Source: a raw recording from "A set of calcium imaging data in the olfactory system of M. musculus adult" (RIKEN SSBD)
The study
In vivo two-photon GCaMP imaging at several levels of the adult mouse olfactory system (sensory neuron cell bodies, their axon terminals in glomeruli, mitral/tufted cells), comparing activity during nasal airflow and during odors at several dilutions.

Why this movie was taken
It is one recording in an odor series, here fenchone 1:100 (dilution inferred from the file name). The mouse is living and tracheotomized, with artificial sniffing, one cycle per 0.6 s (inferred). GCaMP3 reports calcium in mitral/tufted cells of the olfactory bulb (dendrites in glomeruli, inferred). Both panels show the same 509 x 509 µm field. Left: fluorescence in gray. Right: dF/F against the mean of 48-53 s; black no change, red +30%, yellow +80%, white +150% or more, blue -25%, cyan -50%. There are 88 frames, 0.429 s apart, 3-frame running mean, from 39.9 to 77.3 s of an 81 s recording. Odor onset is not recorded; about 55 s is inferred from sampled trials of the series; the offset is not given. No motion or bleaching correction. Single sniffs are not resolved; fast flicker or banding may be aliasing.

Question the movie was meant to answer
Does mitral/tufted cell calcium change around the odor presentation, and if so where, when and in which direction?

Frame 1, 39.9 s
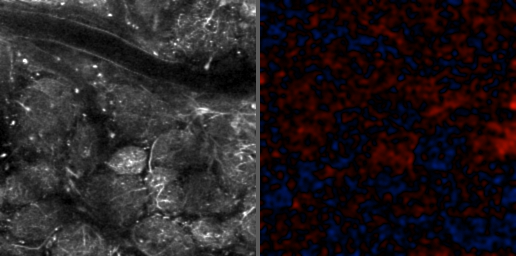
The dendritic tufts of mitral and tufted cells fill the glomeruli of this olfactory bulb, and GCaMP3 inside them reports their calcium. The rounded patches of neuropil, packed side by side with fine bright processes running through and between them, are probably individual glomeruli. A large surface vessel crosses the tissue as an unlabelled band. From other work, each glomerulus collects axons from sensory neurons expressing one odorant receptor, and these release glutamate onto the tufts. Local periglomerular and short-axon cells inhibit the tufts and the sensory terminals, so an odor can raise calcium in some glomeruli and lower it in others. Sensory neurons also respond to airflow pressure, so artificial sniffing alone can drive mitral/tufted cells. Fenchone, expected near 55 s, will test how odor input changes that background.

For now the system is in its pre-odor state. Most tissue sits close to the 48–53 s reference, with weak, patchy departures in both directions. Some departures match glomerular outlines: the compact bright glomerulus and a dendrite-rich one near the field edge are modestly above reference, while a neighbour between them is slightly below. This may be airflow-driven activity caught at one moment of the sniff cycle, since mitral/tufted calcium in other mice follows the sniff rhythm without odor (PMC7378796). Spontaneous fluctuation is the alternative; one moment cannot tell whether the change is fast or slow.

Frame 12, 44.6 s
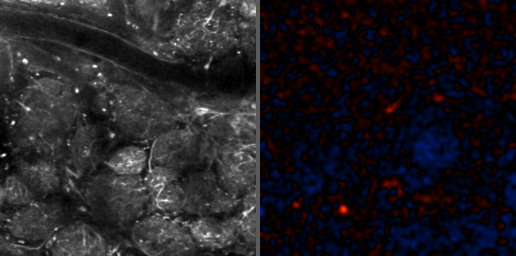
Without odor, the mitral/tufted network fluctuates partly in common, and the rhythm points to the artificial sniff. At 40.3–40.8 s the compact bright glomerulus (to about +13%), the dendrite-rich edge one, the small glomerulus beneath the neighbour and a pair at the lower margin rise together. Smaller shared rises follow at 42.0 and 43.3 s, with falls to or just below reference between them; the neighbour dips most clearly, to about −6% at 44.6 s. A 0.6 s sniff sampled every 0.43 s should appear as a false beat of about 1.5 s, close to this spacing. The swings are therefore probably real sniff-locked calcium shown at a false, slow pace and shrunk by the running mean. Glomeruli across the vessel and the large one below the compact glomerulus barely join in, so airflow drive is not equal everywhere.

Some signals are smaller than a glomerulus. A patch at the lower margin of the compact glomerulus stays raised from 42.5 s and weakens by 44.6 s. A small oval spot in the gap between glomeruli climbs after 42.9 s to about +35% while the tissue around it stays flat. It is about the size of a small cell body, so it is probably one cell with its own calcium activity. Any fenchone response must exceed this background.

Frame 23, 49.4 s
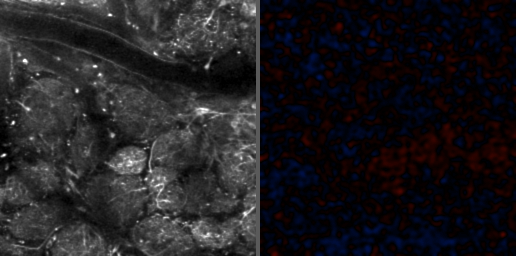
The shared pre-odor rhythm continues, still before the expected odor. The neighbour of the compact glomerulus is near reference by 46.3 s. At 46.8 s the compact glomerulus, the dendrite-rich edge glomerulus and a pair at the lower margin are modestly raised (about +4 to +7%), the lower pair having been slightly below reference at 44.6 s; most of this fades by 47.6 s, and weaker rises return near 48.1 and 49.4 s. Their spacing of about 1.5 s fits sniff-locked activity seen through slow sampling better than a bulb-wide change in excitability. At 49.4 s the rise spans the compact glomerulus, its neighbour and the edge one as a band, as expected if the scan meets different glomeruli at different moments of the sniff.

The spot between glomeruli peaks near +50% at 45.9 s, weakens by 47.6 s and has nearly gone by 48.5 s. Its roughly 5 s rise and fall, with no matching change around it, favours a calcium transient in one cell over focus drift.

Because the reference starts at 48 s, the later quiet is partly built in.

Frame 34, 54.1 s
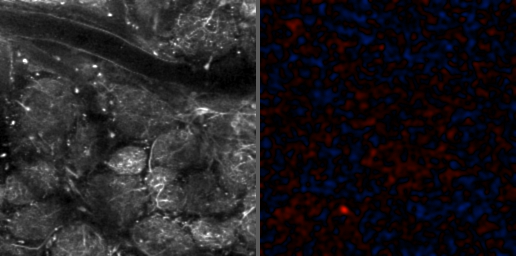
The mitral/tufted network is still in its pre-odor state at 54.1 s, with no glomerulus showing a sustained rise or fall that could mark fenchone's arrival. The compact bright glomerulus and its neighbour keep swinging as a pair by only 2–5%: up at 49.4 s, down at 50.6 s, near reference at 51.1 s, down at 51.9 s, up at 52.8 s and up again at 54.1 s. This is the same beat of about 1.5 s, so it is most simply sniff-locked calcium displayed too slowly; the field-wide dip at 50.2–50.6 s is one trough of it. A glomerulus near the opposite field edge instead rises at 51.1–51.5 s and falls at 53.2 s, more slowly and out of step, so it probably follows a different, less sniff-bound drive.

At 54.1 s the spot in the dark gap between glomeruli brightens again, well above its surroundings, having begun near 53.2–53.7 s. It is the same small cell body or process that was active from 42.9 to 48.5 s, so its activity recurs without odor.

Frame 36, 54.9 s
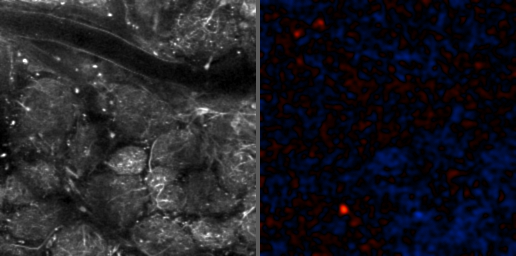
The airflow-driven rhythm reaches another trough, and fenchone has not yet visibly changed it. The compact glomerulus and its neighbour go from slightly raised at 54.1 s to near reference at 54.5 s and weakly below at 54.9 s (about −6% and −3%), with the edge glomerulus and the lower pair down too. The depth matches the troughs at 50.6 s and earlier, and the timing fits the same beat of about 1.5 s, so this is not evidence that inhibition or reduced sensory input has begun.

The spot in the gap between glomeruli persists and strengthens to about +35%, while adjacent neuropil stays near reference. This fits another local calcium rise in the same cell or process that was active earlier, though the running mean stretches brief events. Two new spots lie in or beside the dark vessel, where low baseline inflates dF/F, so they are poor evidence of neuronal activity.

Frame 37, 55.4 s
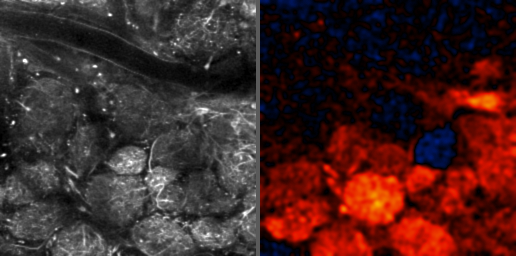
Fenchone has very probably reached the nose: many mitral/tufted tufts raise calcium together within one or two frames, far beyond the earlier fluctuations. The large glomerulus below the compact one responds most among the glomeruli, to about +40%. Several along the lower margin and the edge glomerulus rise by about 20–30%, and the compact one only about 15%. Glutamate from odor-activated sensory axons is the likely drive, with graded receptor affinity and local circuits shaping the differences. Because the running mean blends neighbouring frames, exact onset and order are unresolved.

The compact glomerulus's neighbour instead falls weakly below reference across its whole outline, while surrounding tissue rises. Such opposite signs at a shared border argue against drift. This tuft followed the sniff before the odor, so it had airflow-driven input to lose; in other mice, suppressed tuft calcium nearly always came with less glutamate arriving (PMC8059884), which favours reduced sensory release, perhaps through presynaptic inhibition, over direct inhibition of the tuft. Most glomeruli near and across the vessel stay near baseline, but a strip along the vessel margin rises by nearly 40%, perhaps dendrites or part of another glomerulus, and a dim rounded patch beside the vessel begins to rise.

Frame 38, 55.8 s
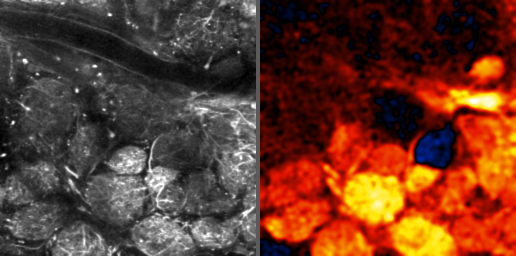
Fenchone's excitation is still building: the tufts that led at 55.4 s climb further and weaker ones join, so sensory input is probably still growing or summing over sniffs. GCaMP3 kinetics and the running mean also stretch the ramp. The large glomerulus below the compact one reaches about +80–90%, and one at the lower margin nearly catches up. The compact glomerulus rises only to about +35–40%. The strip along the vessel margin reaches about +100%, and the dim rounded patch beside the vessel climbs from under +20% to about +60%; its low baseline may inflate its size.

The neighbour stays below reference, perhaps slightly deeper, although light from active tissue around it should mask a fall. Along its edge, a thin process brightens with the small glomerulus beneath, probably an apical dendrite supplying that tuft. This sharp boundary strengthens the case for glomerulus-specific suppression, by local inhibition or reduced sensory drive. A dim glomerulus nearer the vessel remains only weakly below reference.

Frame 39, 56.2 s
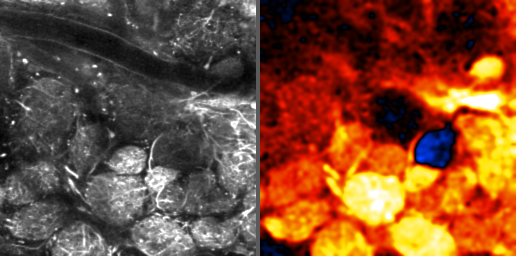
Fenchone's drive is now recruiting weakly responding mitral/tufted tufts while the strong responders keep climbing. The large dim glomerulus on the side away from the dendrite-rich edge, still below +10% at 55.8 s, rises to about +20% in a grainy pattern filling much of its outline. The smaller glomerulus beside it passes +50%, along with a process leading out of it. A 1:100 dose probably engages lower-affinity receptors too, though slow calcium build-up could bring weak inputs into view late, and scattered light may add to the faint rise elsewhere.

The large glomerulus below the compact one exceeds +100%, and thick processes beside it, probably dendrites, rise too. The compact glomerulus reaches only about +50%, so its lower response is not simply a delay of one or two frames.

The suppressed neighbour deepens only slightly, to about −10% on average and −20% in its most suppressed part. Inhibition that grows with surrounding excitation, or loss of its own airflow-driven input, would fit; light from the bright tissue around it may hide part of the fall. The dim glomerulus nearer the vessel stays near or just below reference, so recruitment remains selective.

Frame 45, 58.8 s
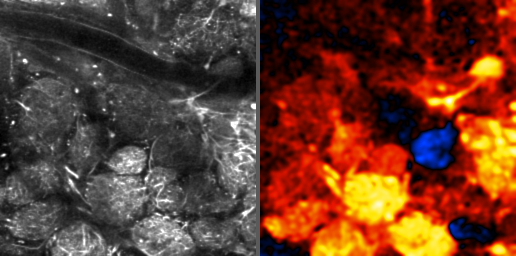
Fenchone's response has passed from shared recruitment to glomerulus-specific time courses. The strongest tufts are only easing from their peak: the large glomerulus below the compact one goes from near +130% to about +90%, and the edge glomerulus remains above +70%. The small glomerulus under the suppressed neighbour instead falls from about +95% at 56.2 s to near reference by 58.4 s, and its probable apical dendrite dims with it, supporting their link. Part of the vessel-margin strip also collapses, leaving an active process leading toward the still-raised rounded patch; the strip therefore mixed transient and sustained elements.

At the lower margin, one glomerulus of the earlier pair drops from about +45% at 56.2 s to around or slightly below reference by 58.4 s, reaching −10 to −15% in its most suppressed parts, while its partner stays above +80%. Delayed local inhibition could overtake its excitation, or sensory adaptation could end it; in two repeat trials the same glomerulus fades but stays just above reference, so the fall is firmer than the reversal. The first suppressed glomerulus remains low throughout, about −15%. Such divergence argues against simple odor removal or bleaching, though odor offset remains unknown.

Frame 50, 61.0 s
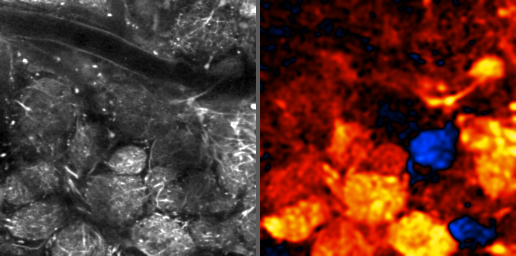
Fenchone's excitation is now decaying in some mitral/tufted tufts while it holds or recovers in others. The large glomerulus below the compact one slides from about +90% to +60%, along with the thick processes beside it, and a lower-margin glomerulus fades to roughly +40%. A glomerulus near the lower corner, away from the edge glomerulus, dips from about +50% to +35% at 59.2–59.7 s and then returns to about +60%, while the partner of the suppressed lower one stays at +70% or more. Uniform bleaching or simple odor withdrawal would not produce this mix. Sensory adaptation and growing inhibition probably weaken some inputs, while sustained glutamate release or recurrent excitation could hold others.

Both suppressed glomeruli stay low, and the lower one now fills more of its outline, at about −10%. The probable apical dendrite beside the first dips just below reference from about 59.2 s, perhaps inhibition following its early excitation, though drift at this thin edge is possible.

Several glomeruli, including the compact and the large dim one, brighten briefly together near 60 s, then fade. Sniff aliasing is the simplest reading, and part of the corner glomerulus's swing may share it.

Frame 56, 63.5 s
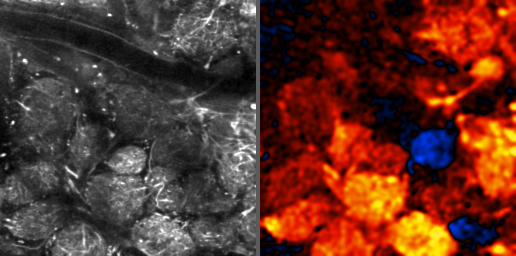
A dendrite-rich glomerulus across the vessel, raised by less than 10% through fenchone's first 5 s, now joins strongly. Its tufts begin a steeper rise at about 61.0–61.8 s, reach roughly +30–45% by 63.1 s and then level off. The rise fills the glomerular outline and follows its branching dendrites, and the tissue does not shift sideways, so drift is unlikely. GCaMP3 kinetics cannot explain so long a delay. Slow recruitment of weakly sensitive sensory neurons, whose glutamate signals can build up over many sniffs in other mice (PMC8059884), or release from local inhibition could; the movie cannot separate these. A rebound after odor offset is unlikely while other glomeruli stay strongly excited.

Elsewhere excitation mostly wanes. The lower-corner glomerulus falls back to about +40–45%, so its recovery was transient; the compact glomerulus and the rounded patch beside the vessel also weaken. The edge glomerulus and the large one below the compact glomerulus fall little. Both suppressed glomeruli stay low, which suggests that odor-evoked inhibition, or loss of their airflow drive, has not yet ended.

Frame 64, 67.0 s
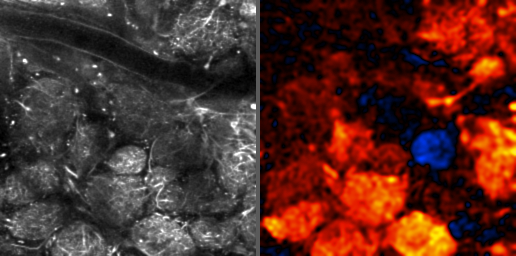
Fenchone's response is now in a slow, gradual decline, with no abrupt step that would mark odor offset. The large glomerulus below the compact one drops from about +60% to roughly +45%, mostly near the end of the interval, and the thick processes beside it dim as well. The partner of the lower suppressed glomerulus and the edge glomerulus lose somewhat less, while the late-joining one across the vessel holds near +30%. Sensory adaptation or fading odor input would explain this, with sustained glutamate release or recurrent excitation probably keeping some tufts active.

The two suppressed glomeruli begin to separate. The lower one breaks into patches and moves back to about reference, although its excited partner remains strong, whereas the first stays about 10–13% below reference across its outline. Suppression therefore does not simply follow the nearest excited neighbour; each glomerulus probably has its own balance of local inhibition and sensory drive.

The lower-corner glomerulus dips around 65 s and partly recovers, within the range of its earlier swings.

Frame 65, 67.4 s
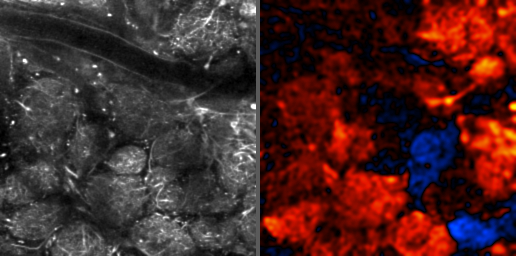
Fenchone's excitation takes its first abrupt step down, and net suppression spreads into more tufts. The excited partner of the lower suppressed glomerulus drops from about +55% to +25%, the large glomerulus below the compact one falls from about +45% to +25%, and another at the lower margin falls from about +35% to +13%. The compact glomerulus slips to reference, and the small one under the first suppressed glomerulus goes below it. The lower suppressed glomerulus refills to about −15 to −20%, so its return toward reference at 67.0 s was not a lasting recovery.

The first suppressed glomerulus does not deepen, the late-joining one across the vessel holds, and the large dim glomerulus is steady or slightly up, so this is not a uniform brightness loss. Odor withdrawal probably begins here, because the same step comes at the same time in two repeat trials, which random movement would not do. The loss of sensory drive could unmask inhibition that outlasts it, and a surge of local inhibition remains possible. The running mean spreads the change, so the underlying fall must be steeper than one frame shows.

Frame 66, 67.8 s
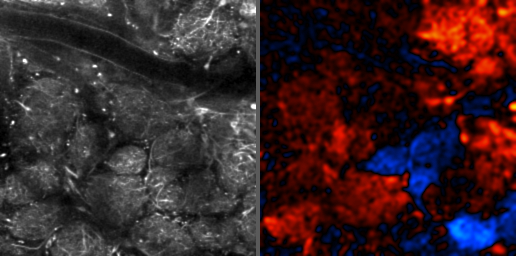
Mitral/tufted excitation keeps falling over a second frame, which favours a real loss of fenchone drive, probably odor offset, over a one-frame artifact. The excited partner of the lower suppressed glomerulus drops from about +25% to reference. The large glomerulus below the compact one falls to roughly +15%, and the edge glomerulus and the rounded patch beside the vessel also weaken. The running mean spreads a sharp step over about three frames, so the drop may have been faster than it looks.

The compact glomerulus is now about 13% below reference across its whole outline. The small glomerulus under the first suppressed one and the lower suppressed glomerulus deepen too, the latter to about −25%. Inhibition outlasting excitatory input, or adapted sensory terminals, probably pulls these tufts below their airflow-driven level, though a fresh surge of inhibition could do the same. The first suppressed glomerulus barely changes.

The late-joining glomerulus across the vessel holds near +33%, so neither bleaching nor a global brightness loss explains the fall. If offset is only now, its rise at 61 s was not an offset rebound.

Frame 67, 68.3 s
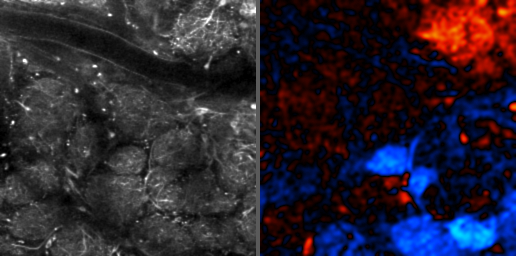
Fenchone's withdrawal is now the best explanation, because excited and suppressed mitral/tufted tufts move in opposite directions. The edge glomerulus drops to around reference and the large one below the compact glomerulus keeps only patchy, weak elevation. Meanwhile the first suppressed glomerulus, low since 55 s, eases to about −5%, continuing a gradual climb from −12% at 67.0 s. Odor-evoked inhibition probably lifts there, or its airflow-driven input resumes; a global brightness loss would have darkened it further. Opposite-signed activity after an odor ends is known from other mouse bulbs (PMC13066794).

Other tufts undershoot. The compact glomerulus and the small one under the first suppressed glomerulus reach about −25 to −30%, the lower suppressed one about −35%, and its formerly excited partner crosses to about −25%. Inhibition outlasting excitation, or sensory terminals still adapted or presynaptically inhibited, could do this. The probable apical dendrite stays low with the small glomerulus while the glomerulus it borders recovers, again supporting their link.

The late-joining glomerulus across the vessel holds near +33%, so its activity outlasts the general fall.

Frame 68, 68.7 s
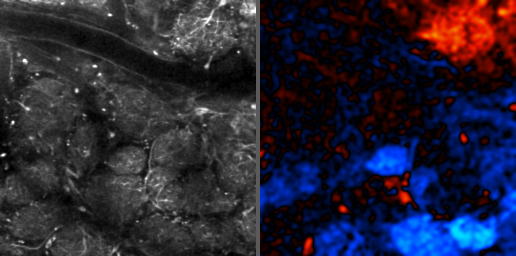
The post-fenchone fall is levelling off in the mitral/tufted tufts that dropped first, while it is still reaching others. The edge glomerulus, around reference at 68.3 s, is now about 12% below it, and raised patches near the vessel margin above it disappear. The compact glomerulus, the lower suppressed glomerulus and its former excited partner keep their undershoot almost unchanged, so they have probably reached the balance between lost odor drive and lingering inhibition or reduced sensory input.

The small glomerulus under the first suppressed one already recovers, from about −25% to −17%, and its probable apical dendrite fades back with it, so undershoots differ in duration. The first suppressed glomerulus comes still closer to reference, continuing its steady release.

A glomerulus on the side away from the edge one, excited during fenchone, dips to about −11%, beyond its pre-odor range, so undershoot is spreading there too. In the gap between glomeruli, the small cell that was active before the odor brightens again to about +35% while its surroundings lie at reference, perhaps released from suppression. The late-joining glomerulus across the vessel still holds near +33%, arguing against a global brightness loss.

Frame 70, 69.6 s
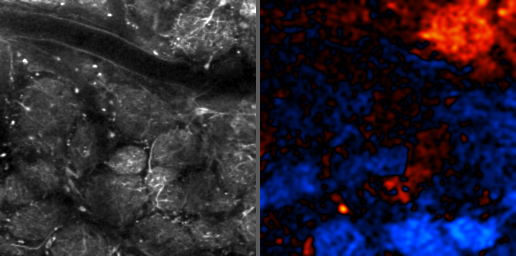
Recovery from fenchone is now overtaking the undershoot in the middle of the field. The first suppressed glomerulus, only just back near reference at 68.7 s, crosses to about +5 to +7% by 69.1 s and stays there, filling its outline. This may be a rebound of tufts released from odor-evoked inhibition, or airflow-driven input returning to well-rested sensory terminals, but it is hardly beyond the pre-odor swings. The small glomerulus beneath it passes reference too, reaching about +10% in its upper part, and its probable apical dendrite returns from below reference with it, again supporting their link.

The compact glomerulus climbs steadily from about −28% to −10%, so its undershoot was brief too. The lower suppressed glomerulus and its former partner ease only slightly, while another along the lower margin stays near −15%. Recovery is therefore set glomerulus by glomerulus, probably by different durations of inhibition or sensory adaptation.

The small cell in the gap between glomeruli climbs fastest of all, from about +35% to +65%, with no rise around it, so it is probably driven by odor withdrawal itself rather than by light from nearby tufts. The late-joining glomerulus across the vessel remains near +33%, about 2 s after the likely offset.

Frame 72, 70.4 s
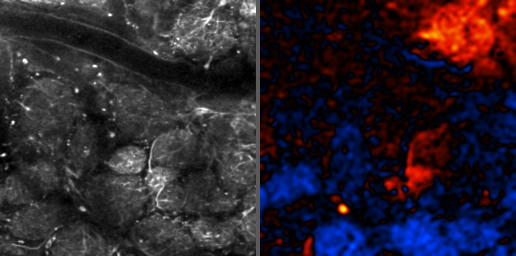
Release from fenchone is turning into a rebound in the middle of the field. The small glomerulus under the first suppressed one climbs from about +7% to +20%, now above any pre-odor swing, and its probable apical dendrite rises with it, standing out above the glomerulus it borders. That glomerulus gains only slightly, to about +7 to +10%. Airflow-driven input returning to less inhibited tufts, or rebound firing after inhibition, could produce this. A thin dip along the vessel wall hints at slight tissue shift, which could exaggerate the dendrite's edge but not the rise of a whole tuft.

The strongest local signal is the small cell in the gap between glomeruli, which peaks near +85%, above its earlier transients, over flat surroundings. It showed no excess over neighbouring tissue for most of the odor period, so it behaves like an OFF cell: suppressed or silent during fenchone and excited after it ends.

The compact glomerulus reaches reference by 70.4 s, about 2 s after its lowest point. The lower suppressed glomerulus and its former partner ease to roughly −13% and −20%, so the lower margin is recovering too, only later. A glomerulus toward the opposite side holds an undershoot of about −13%. The late-joining glomerulus stays near +33%, with no sign of decay, suggesting sustained input or recurrent excitation there.

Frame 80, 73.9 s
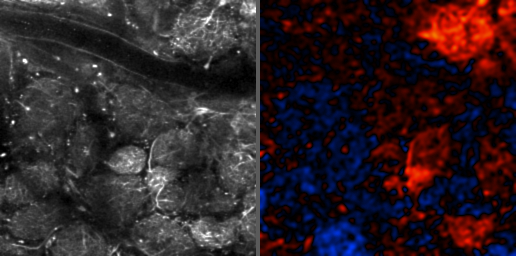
The mitral/tufted network is still rebalancing after fenchone, and the lower margin now follows the middle of the field from undershoot into rebound. The lower-margin glomerulus nearest the edge glomerulus climbs from about −13% at 70.4 s to reference by 71.7 s, passes it by 72.1 s and holds near +10 to +17%. Its neighbour only reaches about reference, and one farther along stays near −12 to −16%. Fading inhibition, or returning airflow input to sensory terminals recovering from adaptation, could drive this, with a different duration in each glomerulus.

The small glomerulus under the first suppressed one, with its probable apical dendrite, holds at about +20–30%, and the first suppressed glomerulus stays weakly raised. More than 3 s at a plateau makes ordinary fluctuation less likely, though a lasting focus shift is possible.

The edge glomerulus moves from just below reference to about +7% at 73.9 s, too briefly to call recovery. The small cell in the gap between glomeruli holds near +85% until about 71 s and then falls to about +20% by 73.9 s, so its post-odor transient lasts roughly 5 s, like the one before the odor. The late-joining glomerulus remains near +30%.

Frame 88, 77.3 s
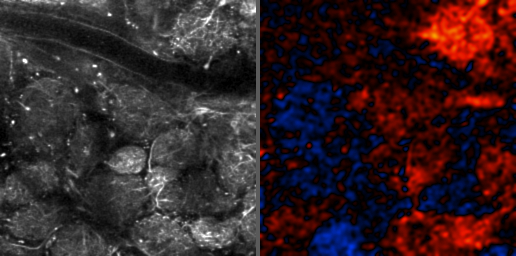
The mitral/tufted network has not returned to its pre-fenchone state about 9 s after the likely offset, as rebound eases in the middle of the field and spreads along the lower margin. The small glomerulus under the first suppressed one slips unevenly from about +25% to +17%, and its probable apical dendrite fades with it by 77.3 s. The lower-margin glomerulus nearest the edge glomerulus climbs to about +20%, and its neighbour joins weakly, while the next one stays near −12%. The edge glomerulus holds its weak elevation, so its recovery now looks real. Differing durations of inhibition or sensory adaptation remain the likely cause.

A large glomerulus toward the opposite side stays slightly low, at about −5%, and the one below it remains at −5 to −10%, so undershoot there is slow to clear.

The part of the vessel-margin strip that flashed at odor onset brightens again, slowly at first and most clearly from 76.9 s, to about +20%. The same late rise occurs in two repeat trials, and the tissue neither shifts nor loses sharpness here, so dendritic calcium is more likely than movement.

The late-joining glomerulus remains near +32%, which a transient odor alone does not explain.

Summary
Mitral and tufted cells receive odor input through dendritic tufts in glomeruli, where sensory axons excite them and local interneurons inhibit them. Before fenchone (39.9–54.9 s), many tufts swung together by a few percent about every 1.5 s, the beat expected when a 0.6 s sniff is sampled every 0.43 s, so airflow-driven activity is the likely source. At about 55.4 s many glomeruli rose together. The large one below the compact glomerulus exceeded +100% by 56.2 s, while the compact glomerulus's neighbour fell to about −10 to −15% and stayed low. Responses then diverged: the small glomerulus beneath that neighbour fell from about +95% to near reference by 58.4 s, a lower-margin one went from about +45% to slightly below reference, and a glomerulus across the vessel rose steeply only from 61.0–61.8 s. From 67.4 to 68.3 s excitation collapsed, probably at odor offset. Several tufts undershot by 25–35% while the first suppressed glomerulus recovered gradually. One small cell between glomeruli peaked near +85% at 70.4 s. Recovery and weak rebound followed glomerulus by glomerulus, and the late joiner stayed near +33% to 77.3 s. Sensory drive, adaptation and inhibition of differing duration probably combine to produce this.

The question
Yes: mitral/tufted calcium changes around the expected odor time, in both directions and by glomerulus. The frames at 55.4–56.2 s show widespread excitation beside one suppressed glomerulus, well beyond the fluctuations before 55 s. At 63.5 s two glomeruli are suppressed and the late one across the vessel is raised. At 68.3 s excitation has collapsed, undershoots appear and the first suppressed glomerulus is nearing reference.

The movie answers where and in which direction clearly, but when only partly: odor timing is inferred and the running mean blurs onset and offset. Two repeat trials of the same odor show the same onset, collapse, undershoots and first suppressed glomerulus, so these follow the stimulus schedule. The mild suppression of the lower-margin glomerulus during the odor does not recur. Without a blank, the movies cannot prove that every change, especially the late one, is caused by fenchone, nor identify its mechanism.

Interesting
1. The glomerulus across the vessel rises about 6 s late and outlasts the likely offset by 9 s. It does so again in both repeats, steeply in one and slowly in the other, each time starting from nearly the same resting brightness. A lasting focus shift is therefore unlikely; slow recruitment or recurrent excitation could explain it. I am confident that it is locked to the trial, less so that fenchone rather than the delivery sequence causes it. Blanks and varied odor durations would test this.

2. Odor offset turns responses over: excited tufts undershoot, suppressed ones recover and rebound, and one small cell in the gap between glomeruli, with no signal above its surroundings for most of the odor, peaks about 2–3 s after offset in all three trials. Opposite-signed OFF activity is known in mouse bulb (PMC13066794). I am confident of the pattern, but not of its cause or the cell's type. Imaging sensory terminals alongside tufts, with local GABA receptor block, would separate inhibition from lost input; in other mice, suppressed tufts mostly lose glutamate input (PMC8059884).

3. The process bordering the first suppressed glomerulus follows the small glomerulus beneath it closely through excitation, undershoot and rebound, and not the glomerulus it borders. It is probably that tuft's apical dendrite; I am fairly sure, since measured sideways drift stays below about 1 µm. A z-stack or single-cell dye filling would trace it.

